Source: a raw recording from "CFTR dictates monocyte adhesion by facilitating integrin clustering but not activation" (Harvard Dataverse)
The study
The authors ask how the cystic fibrosis protein CFTR affects monocyte adhesion and the integrins involved. This part of the dataset records monocytes in a flow chamber on three experiment days, with or without the chemokine CCL2 and with 0, 10 or 50 µM CFTR inhibitor.

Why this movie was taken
It is one of many fields recorded to compare these conditions. This one has no inhibitor and no CCL2 (the latter inferred from the folder label). 'Adherence' names the assay, not the behaviour of each cell. The paper describes a chamber coated with P-selectin and ICAM-1; the cell source for this assay and the shear stress are not recorded. Single-panel transmitted light with DIC-like relief, no fluorescence; integrins are not labelled. Flow runs right to left (inferred); the dark band at the bottom appears to be the channel wall. About 0.97 µm per pixel (inferred); 30 raw frames, 0.1 s apart (inferred), 0 to 2.9 s, without registration or shading correction. Time since flow began is unknown, and cell density differs between fields.

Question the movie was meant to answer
How do monocytes in this field behave under flow over about 3 s, without CCL2 or CFTR inhibitor: which move, how far, and which stay in place?

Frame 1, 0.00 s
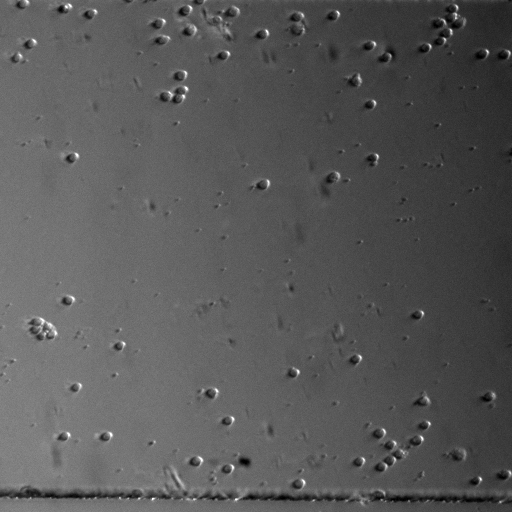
The system is a minimal stand-in for an inflamed vessel wall: monocytes in flowing fluid over a surface reported to carry P-selectin and ICAM-1. In leukocytes generally, PSGL-1 on the cell binds P-selectin through fast-forming, short-lived bonds, so a cell is tethered and rolls as bonds break at its rear and form at its front. β2 integrins such as LFA-1 then bind ICAM-1; chemokine signalling, here CCL2 through CCR2, normally shifts them to high affinity and arrests the cell. The study asks whether CFTR, an anion channel, influences this step. This field has neither inhibitor nor added CCL2, so it probes baseline adhesion.

Several dozen monocytes lie in roughly one focal plane, consistent with cells settled at or near the coated surface. Most are compact, rounded and single, with little sign of spreading, as expected of cells that are rolling, freshly arrested or merely settled. Others touch in small groups, including a trio below a single neighbour in the close-up, and one tight aggregate holds several cells, so cell-cell contact may also hold some in place. The tiny bodies between them are probably platelets or debris. One frame cannot separate rolling from firm adhesion; displacement along the flow will.

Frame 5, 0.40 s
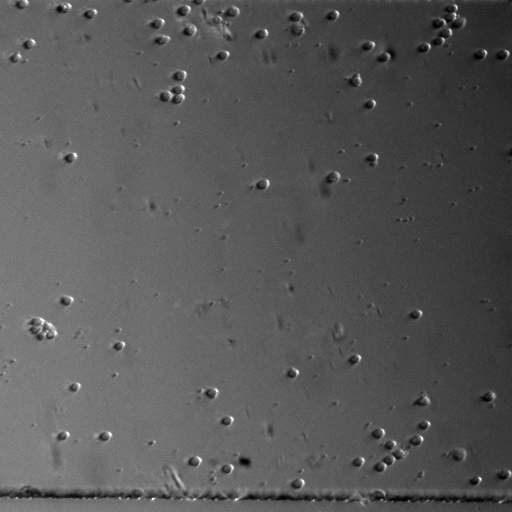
The monocytes have sorted into slow movers and holders, with no integrin-activating chemokine supplied. Many single cells creep only about 0.5–1.5 µm downstream in 0.4 s, roughly 2–3 µm/s, while others, including the large aggregate and several irregular or granular cells, hold position. The small bodies stay fixed too, so this is not stage drift. In other flow chambers, untethered cells near the wall usually travel far faster, so the movers are probably braked by repeatedly forming and breaking P-selectin–PSGL-1 bonds, that is, rolling. Unknown shear and no visible rotation leave very weak flow or sliding possible.

The upper cell of the trio moves most clearly, about 3 µm in small steady steps across its lower neighbour, while its two companions stay put. Contact therefore does not lock that cell in place, which weakens the earlier suggestion for this group. The stationary pair may be integrin-held, but 0.4 s cannot distinguish firm arrest from a pause between bond ruptures.

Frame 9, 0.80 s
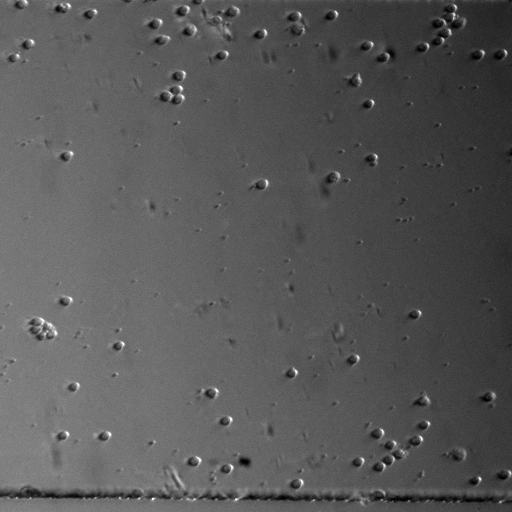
Monocytes keep moving in the same slow modes, but now the fluid's true speed shows: two faint streaks, probably unattached cells, race downstream near the channel wall between 0.60 and 0.80 s. They cover about 200–325 µm per 0.1 s, some 2–3 mm/s, and are not captured. The creeping cells, at about 0.5–1.7 µm in 0.4 s (1–4 µm/s), are therefore roughly a thousandfold slower than free cells, which argues strongly for adhesive braking and against very weak flow. Movers and holders sit close together, where flow should be similar, so the difference between them probably lies in each cell's adhesion.

The isolated monocyte below and downstream of the trio is the fastest attached mover. It barely shifts over the first 0.1 s, then advances to about 4 µm in all, drifting slightly sideways; a load-bearing bond probably gave way before others took up the load. The trio's upper cell slows to about 2 µm, while the upstream holder beneath it shifts by about half a micrometre, perhaps nudged by the contact. Neither of the two movers shows stable arrest, and the holders' integrin state remains untested.

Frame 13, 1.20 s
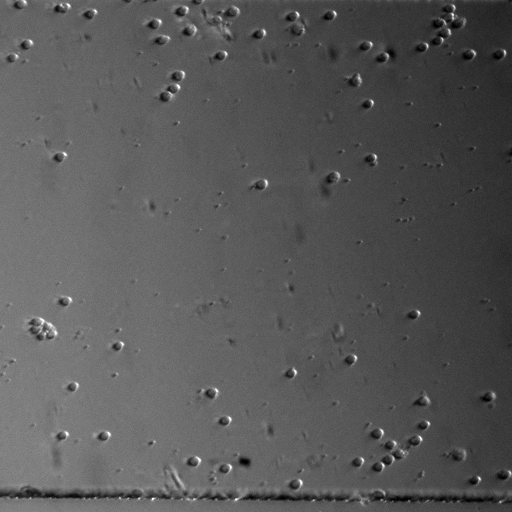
A stationary monocyte has just lost its hold, so stillness for most of a second was not stable arrest. The upstream holder in the trio fades to a ghost where it sits at 0.90 s and is gone by 1.00 s; in the 0.90 s exposure a faint streak runs from it along the flow to the edge of the field, at least 160 µm away. Its last adhesions probably ruptured part-way through that exposure and the fluid swept it off at 1.6 mm/s or more, which makes lysis or a mere loss of focus unlikely. This weakens the earlier idea that both holders were integrin-held; its companion still holds, while the upper cell creeps about 2.5 µm and starts to veer away from the contact.

Elsewhere, a monocyte near the upstream edge slips about 9 µm, mostly between 0.90 and 1.10 s, then slows, as if new bonds caught it. The isolated cell downstream of the trio runs about 6 µm, also fastest by 1.10 s. Most other movers manage only 0.5–1.7 µm and do not speed up together, which argues against a general flow pulse and fits rolling on few, short-lived bonds.

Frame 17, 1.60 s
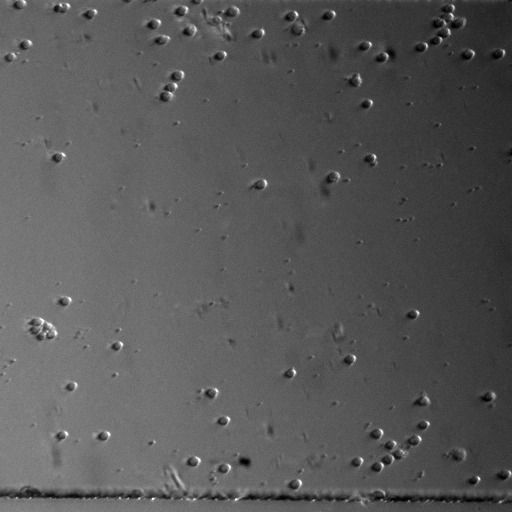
The attached monocytes have settled back to slow creep: none clearly detaches or surges, and both recent fast movers have slowed. The isolated cell downstream of the trio's old position falls from about 6 to 1.5 µm in 0.4 s, and cells near the upstream edge, where the 9 µm slip occurred, each move only about 1 µm. New bonds, probably P-selectin–PSGL-1, seem to have taken up the load. The fluid has not stopped: at 1.50 s a faint streak, probably an uncaptured cell, crosses most of the field within one 0.1 s frame, at 4 mm/s or more. Chemokine-triggered arrest is not needed to explain the slowing, since the isolated cell still creeps.

The trio's former upper cell barely moves for 0.1 s, then advances to about 2.5 µm over its remaining companion, veering slightly away as if steered around it. That companion holds despite the contact and has now outlasted its lost neighbour by 0.6 s, so it is probably bound more firmly, though its integrins remain unseen. Most other movers cover 0.2–1.2 µm, while the aggregate and granular cells hold.

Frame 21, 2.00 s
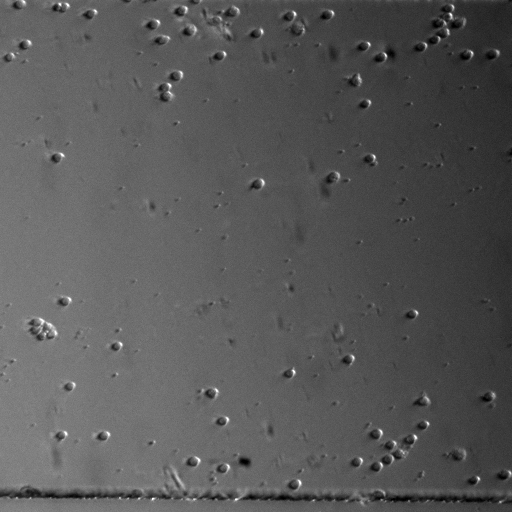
The previous interval's slowdown was temporary: a few monocytes speed up again while most keep creeping, as expected when a handful of short-lived bonds sets each cell's pace. The trio's surviving mover advances about 5–6 µm, fastest between 1.70 and 1.90 s, then slows as it draws level with its stationary companion. Bond rupture followed by recapture, probably P-selectin–PSGL-1, would explain this, though contact with the companion may also slow it. That companion has now held for about 1 s after its other neighbour vanished, strengthening the case for a firmer attachment without identifying the molecule.

Near the upstream edge, where cells had almost stopped, one monocyte now covers about 6 µm, and another in the loose chain near the channel wall moves about 4 µm past slower neighbours, mostly within 0.1 s. Most other movers manage 0.5–2 µm, slightly more than before, so a small rise in flow may contribute; the aggregate and granular cells hold. An uncaptured cell probably streaks past at about 2 mm/s between 1.80 and 1.90 s, yet no attached monocyte clearly detaches, so adhesion still brakes these cells without arresting most of them.

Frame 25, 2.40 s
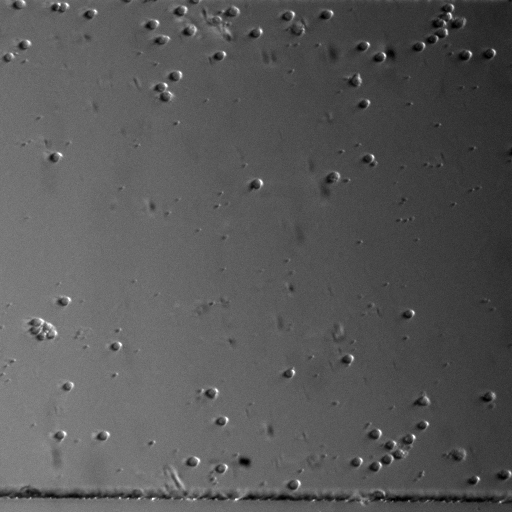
The monocytes stay in slow, braked motion: none clearly detaches or surges, and the largest displacement falls from about 6 to 3–4 µm in 0.4 s. The trio's surviving mover nearly stalls beside its stationary companion until about 2.20 s, then steps past it and ends downstream of it. Contact therefore did not capture it, so any cell-cell adhesion was weak or brief. Its intervals sum to about 19–20 µm in 2.4 s, roughly 8 µm/s without lasting arrest, which fits repeated turnover of substrate bonds, probably P-selectin–PSGL-1. The companion has now held for about 1.4 s since its other neighbour left, despite being passed at close range.

Two well-separated monocytes, one near the upstream edge and one farther into the field, each advance about 3 µm, while most other movers cover only 0.5–2 µm; the aggregate and granular cells hold. Pace still differs between individuals under apparently similar flow, consistent with unequal bond numbers, though integrin engagement in the holders remains untested.

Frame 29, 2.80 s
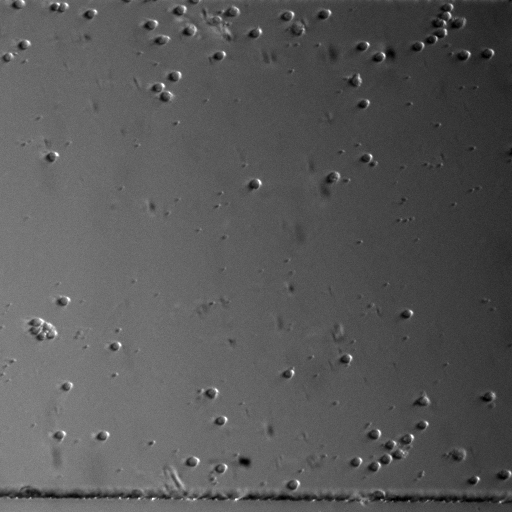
The monocytes stay braked by their surface contacts, and none clearly detaches or arrests from motion. The trio's surviving mover advances about 3 µm in small, fairly even steps and begins to draw clear of its stationary companion, so no strong cell-cell bond pulls it back. It has now covered about 22 µm in 2.8 s, still near 8 µm/s. The isolated cell downstream moves about 3 µm, faster in the second half, while most other movers cover only 0.2–2 µm. Unattached cells earlier crossed the field at millimetres per second, so this pace means adhesive braking, most simply rolling on short-lived bonds, probably P-selectin–PSGL-1, although sliding without rotation remains possible.

The companion has held for about 1.8 s since its other neighbour vanished, and the aggregate and granular cells have also stayed put throughout. Some monocytes therefore adhere persistently without added CCL2, perhaps through basal integrin activity, P-selectin itself (neutrophils hold firmly on P-selectin without chemokine, PMC5291781) or nonspecific sticking. That earlier loss shows why holding for under 3 s cannot prove stable, integrin-mediated arrest.

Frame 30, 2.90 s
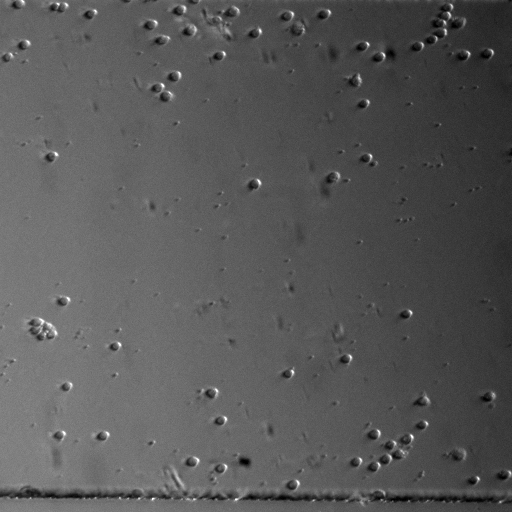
No monocyte visibly changes its behaviour in this last 0.1 s: none clearly detaches, surges or newly arrests. Several single cells, including the trio's surviving mover and the isolated cell downstream, advance no more than about 0.7 µm, a step close to the measurement limit but in line with their earlier creep. The mover's stationary companion, the aggregate and the granular cells hold.

Over 2.9 s, then, most movers creep slowly downstream, a few slip about 4–9 µm in a burst and slow again, and one stationary cell detaches and is swept away by a fluid that carries free cells at millimetres per second. Weak, quickly renewed contacts, probably P-selectin–PSGL-1, could explain this range without CCL2. The persistent holders show that added chemokine is not needed for cells to stay put this briefly, but basal integrin binding and nonspecific sticking remain indistinguishable. CFTR's contribution cannot be judged from this uninhibited field alone; that needs the matched inhibitor and CCL2 fields.

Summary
In a flow chamber reported to carry P-selectin and ICAM-1, fluid drag pushes monocytes downstream while surface contacts hold them back. In leukocytes generally, P-selectin–PSGL-1 bonds support rolling and activated integrins cause arrest. Neither molecule is visible here. Without added CCL2, most single monocytes creep throughout at about 2–3 µm/s, and a substantial minority stay put. Faint streaks, probably free cells, pass at 0.6–0.8, 1.5 and 1.8–1.9 s at roughly 2–4 mm/s, so the creeping cells are braked about a thousandfold and very weak flow is excluded. Pace varies from cell to cell and moment to moment. One monocyte near the upstream edge slips about 9 µm around 0.9–1.1 s, then slows, while its neighbour surges later, between 1.6 and 2.4 s. This timing argues against one shared flow pulse, although a small common rise near 1.8–2.2 s is possible, and fits individual contacts breaking and reforming. A trio shows three outcomes: one cell lets go at 0.9 s and is swept off as a streak; one slides past its companion by 2.4 s; the third holds to 2.9 s. The multicell aggregate and several granular cells never move. Braked creep therefore dominates, and holding for a second does not guarantee lasting attachment.

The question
Largely answered for movement. Of about 60 cells followed from 0.00 to 2.90 s, roughly 40 move downstream, commonly 4–10 µm (median about 6.5 µm), and 17 stay within 1 µm. The fastest travel about 16–23 µm: the trio's survivor (about 22 µm), the isolated cell downstream of it (about 20 µm) and two near the upstream edge (about 19 and 16 µm). The aggregate, several irregular or granular cells and some smooth rounded cells stay in place. One apparent holder is present at 0.80 s but gone by 1.00 s. The fixed small bodies exclude stage drift. Distances depend on inferred scale and timing, but the ratio of free to creeping speed does not. Another untreated field and one 50 µM-inhibitor field also mix creepers and holders, with median creep near 9 µm, so single fields reveal no CFTR effect. Rolling versus sliding, and integrin arrest versus P-selectin-only or nonspecific holding, remain unresolved.

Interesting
1. Holders include many of the larger, granular or irregular monocytes. They may be activated, damaged or a different cell type. I am moderately sure of the trend, not its cause. Viability and CD14/CD16 staining, plus integrin-blocking antibodies, would separate these explanations.

2. Near the downstream end, farthest from the channel wall, what first resembles one monocyte resolves into two side-by-side cells by 2.40 s. Probably one slides out from overlap with a slower partner, suggesting weak contact or stacking; division is implausible this fast. I am fairly sure they separate, unsure how they were attached. Faster imaging with focal sections and L-selectin or PSGL-1 blockade would test cell-on-cell tethering.

3. The trio's lost holder shifted just under 1 µm, away from the cell sliding across it and toward its downstream companion, before letting go. Contact with a passing cell may have strained its last bonds. I am fairly sure of the shift, which is small, and unsure that it caused the release. Counting detachments with and without a recent contact across many fields would test this.

